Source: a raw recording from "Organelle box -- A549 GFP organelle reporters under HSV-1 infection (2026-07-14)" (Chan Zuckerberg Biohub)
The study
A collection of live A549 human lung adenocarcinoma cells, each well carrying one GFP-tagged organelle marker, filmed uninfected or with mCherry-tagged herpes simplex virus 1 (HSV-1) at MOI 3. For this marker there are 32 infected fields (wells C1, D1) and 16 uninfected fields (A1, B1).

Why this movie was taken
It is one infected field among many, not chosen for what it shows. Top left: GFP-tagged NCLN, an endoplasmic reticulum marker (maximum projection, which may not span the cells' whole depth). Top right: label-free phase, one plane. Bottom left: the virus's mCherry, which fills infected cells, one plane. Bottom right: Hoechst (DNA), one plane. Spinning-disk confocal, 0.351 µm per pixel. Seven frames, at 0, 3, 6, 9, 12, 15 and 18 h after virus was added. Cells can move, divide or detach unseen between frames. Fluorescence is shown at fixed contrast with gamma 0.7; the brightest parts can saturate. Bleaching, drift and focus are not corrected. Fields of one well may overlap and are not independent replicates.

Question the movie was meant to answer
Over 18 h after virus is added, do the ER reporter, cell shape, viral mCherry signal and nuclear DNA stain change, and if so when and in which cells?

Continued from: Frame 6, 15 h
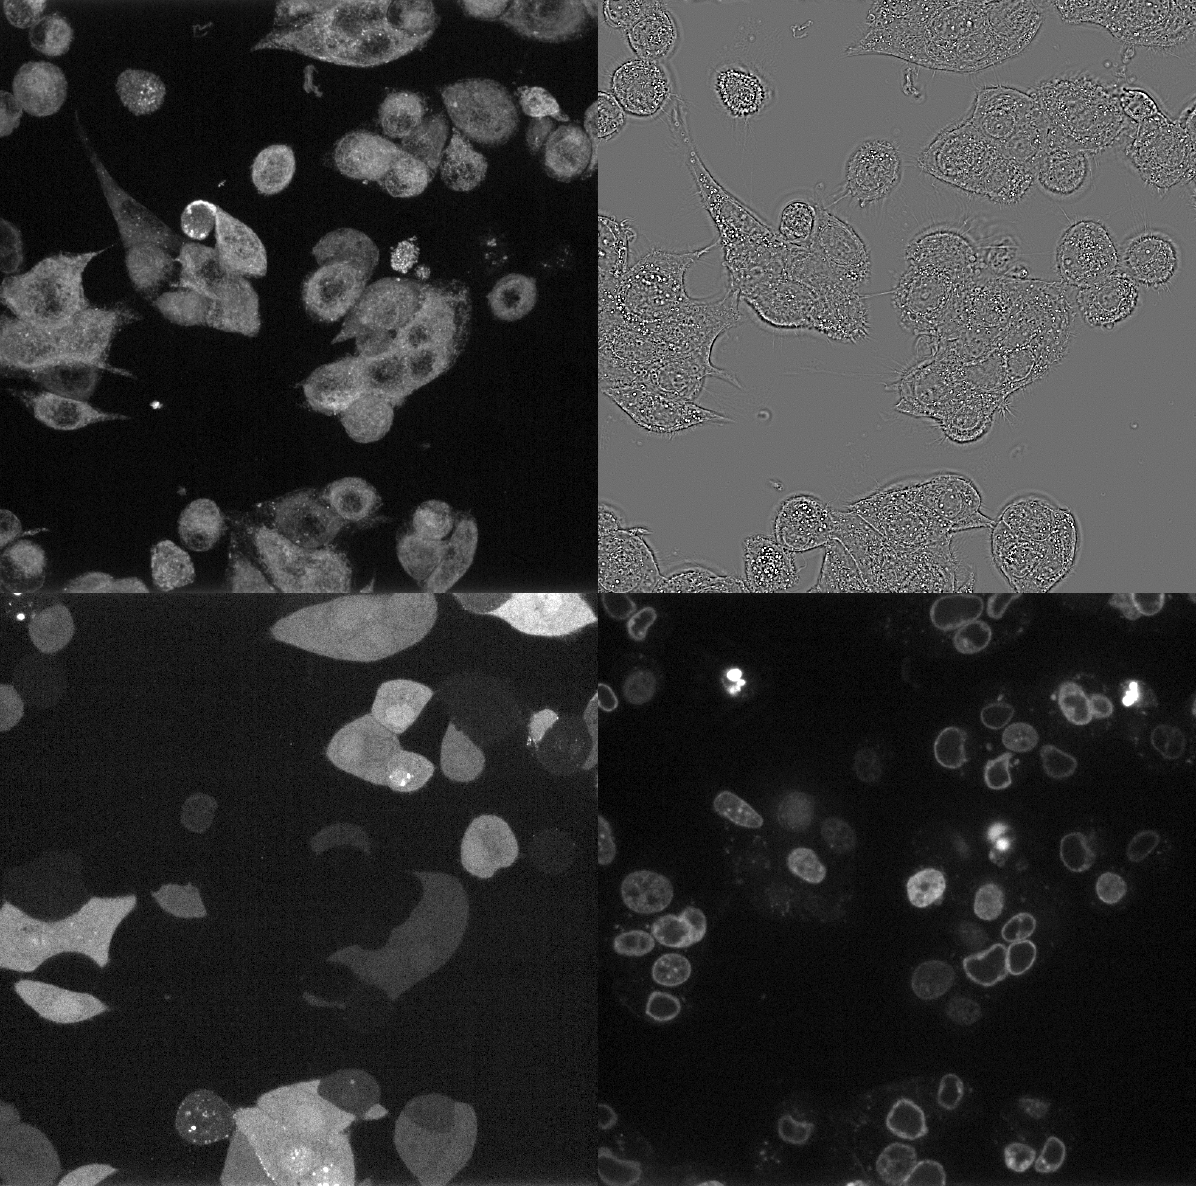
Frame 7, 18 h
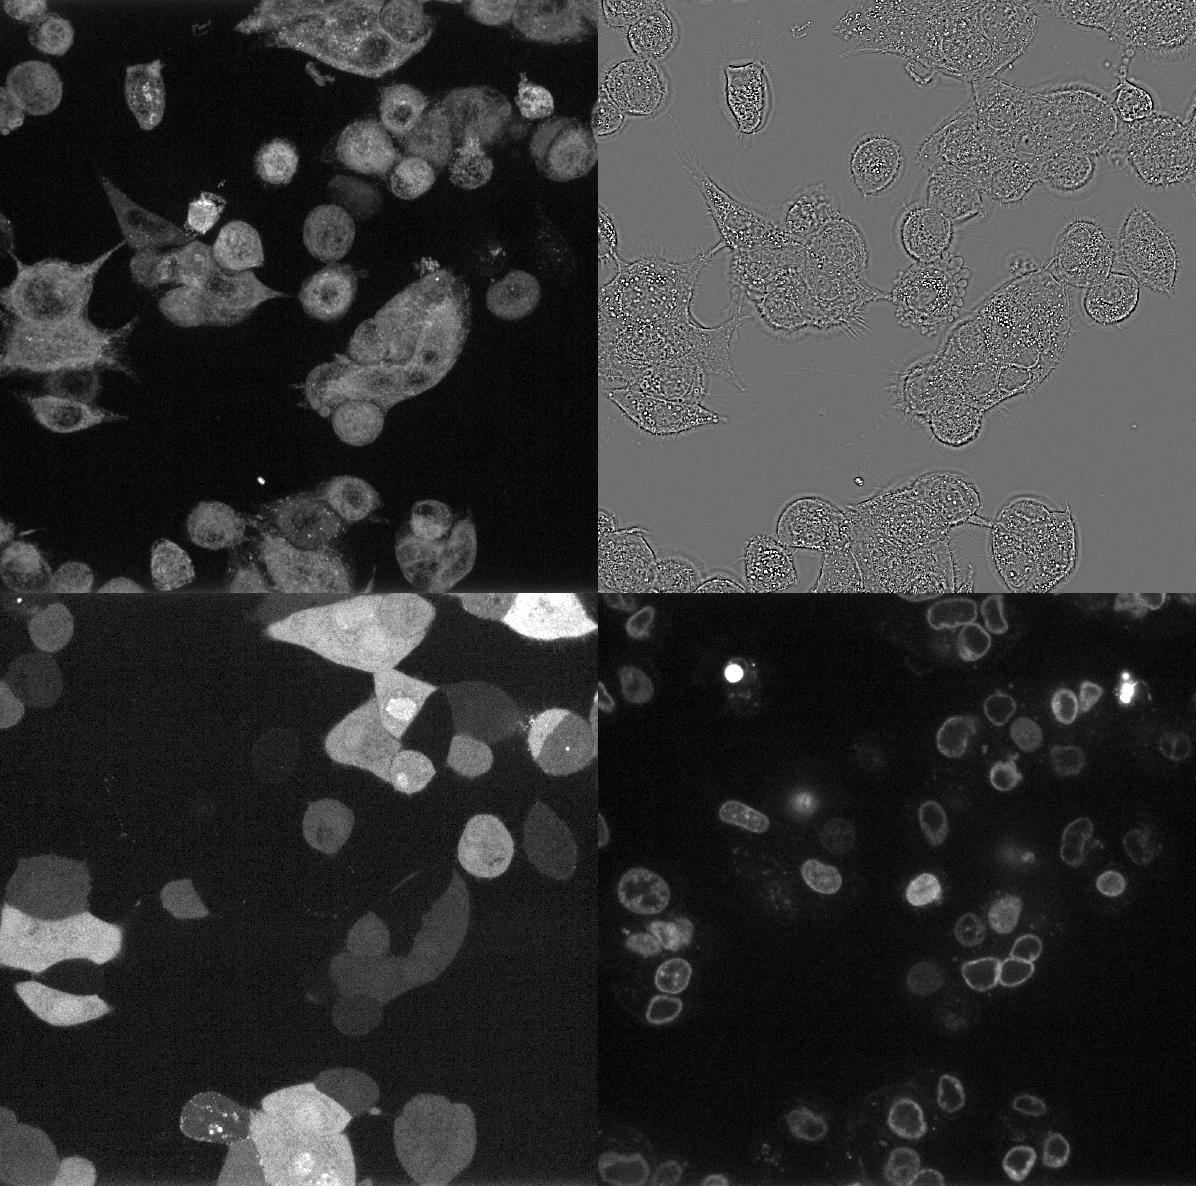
Infection is still recruiting cells at 18 h. The upper cell of the left-edge island has gone from barely detectable to clear mCherry, while its mottled nucleus has opened larger dark patches, probably expanding replication compartments. The isolated round cell at upper centre-left and the faint upper-right cell have also gained signal. In a few strongly expressing cells, mCherry is clearly brighter in the nucleus: the cell just below the upper-edge body shows about 1.5 times its cytoplasmic level, up from about 1.3 at 15 h. Most other positive nuclei exceed their cytoplasm only modestly, as a small diffusing protein might, so nuclear retention of a tagged viral protein is only one explanation.

Cell death has progressed. The tight, edge-labelled cell in the central-left island has shrunk, its DNA has condensed and its faint mCherry is almost gone, probably through leakage. The collapsed upper-left body has become ragged, and its DNA is now one dense sphere.

Fusion is not general: adjoining right-edge cells keep sharply different mCherry levels, and the upper-edge body shows an internal step, so it probably still contains separate cells. NCLN remains cytoplasmic in most cells, with no uniform ER change over 18 h.

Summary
HSV-1 takes over the nucleus and then the whole cell, but these A549 cells respond on different schedules. No viral mCherry was detectable at 0 or 3 h. It appeared in about five cells at 6 h and about 20 at 9 h, then kept strengthening and recruiting cells through 18 h. From 6 h, mottled nuclei increasingly became Hoechst rims around dark interiors, probably because growing replication compartments pushed host chromatin outward, as in other HSV-1 infections (PMC6832731). Meanwhile the sheet retracted from about 62 to 32% of the field, opened gaps and broke into rounded cells and compact islands, consistent with weakened adhesion, although some rounding preceded reporter and one round cell elongated again. Some bodies came to carry even mCherry across several nuclei, probably through fusion, while sharp differences persisted between other neighbours. A few cells died with condensed DNA, none of them strongly expressing. NCLN stayed cytoplasmic in most cells, so the ER marker remained widely distributed while chromatin and shape changed strongly.

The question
Largely answered for reporter, shape and DNA, less so for the ER. Viral mCherry is absent at 0 and 3 h, faint in a few cells at 6 h, widespread but unequal at 9 h, and strong in many at 15 and 18 h. DNA stain shifts to rims from 6 h; at 12 h about 84% of mCherry-positive nuclei measured were rim-like, against about 20% of negative ones and of nuclei in two uninfected fields, where focus alone gives that level. Cell shape changes slightly at 3 h and most between 3 and 9 h, in positive and negative cells. The uninfected fields instead spread, from 66 to 85% and from 51 to 65%, and kept dividing, while a second infected field from this well contracted as this one did, so retraction is linked to infection. NCLN shows local crowding but no uniform reorganisation. It dims by about 40% in covered areas, against 26 to 28% without virus, so much of the dimming is not viral; the excess could be lost protein or changed cell shape. With one field compared per uninfected well, early effects in single cells remain unassigned.

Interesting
1. Chromatin change can precede detectable reporter. The isolated upper-centre cell had a rim nucleus without measurable mCherry at 6 h and was positive at 9 h. Replication may outpace visible reporter; moderately sure, given focus and detection limits. Test with ICP8 staining, a replication inhibitor and finer time steps.

2. Shared cytoplasm may form selectively. Right of centre, a faint mCherry haze spans several nuclei at 9 h, and even mCherry with continuous NCLN surrounds them at 12 and 15 h. Fusion is plausible, but movement or overlap is possible. Test by mixing differently labelled cells, imaging membranes in 3D, and blocking glycoprotein B or H.

3. mCherry becomes brighter inside a few strongly positive nuclei, up to about 1.5 times the cytoplasm by 18 h and already visible at 15 h, whereas the lower round cell holds mCherry puncta from 12 h. These could be nuclear assembly sites and cytoplasmic viral clusters, or aggregates; most other nuclei are only modestly enriched. Test by identifying the tagged protein and co-staining ICP8, capsids and trans-Golgi.

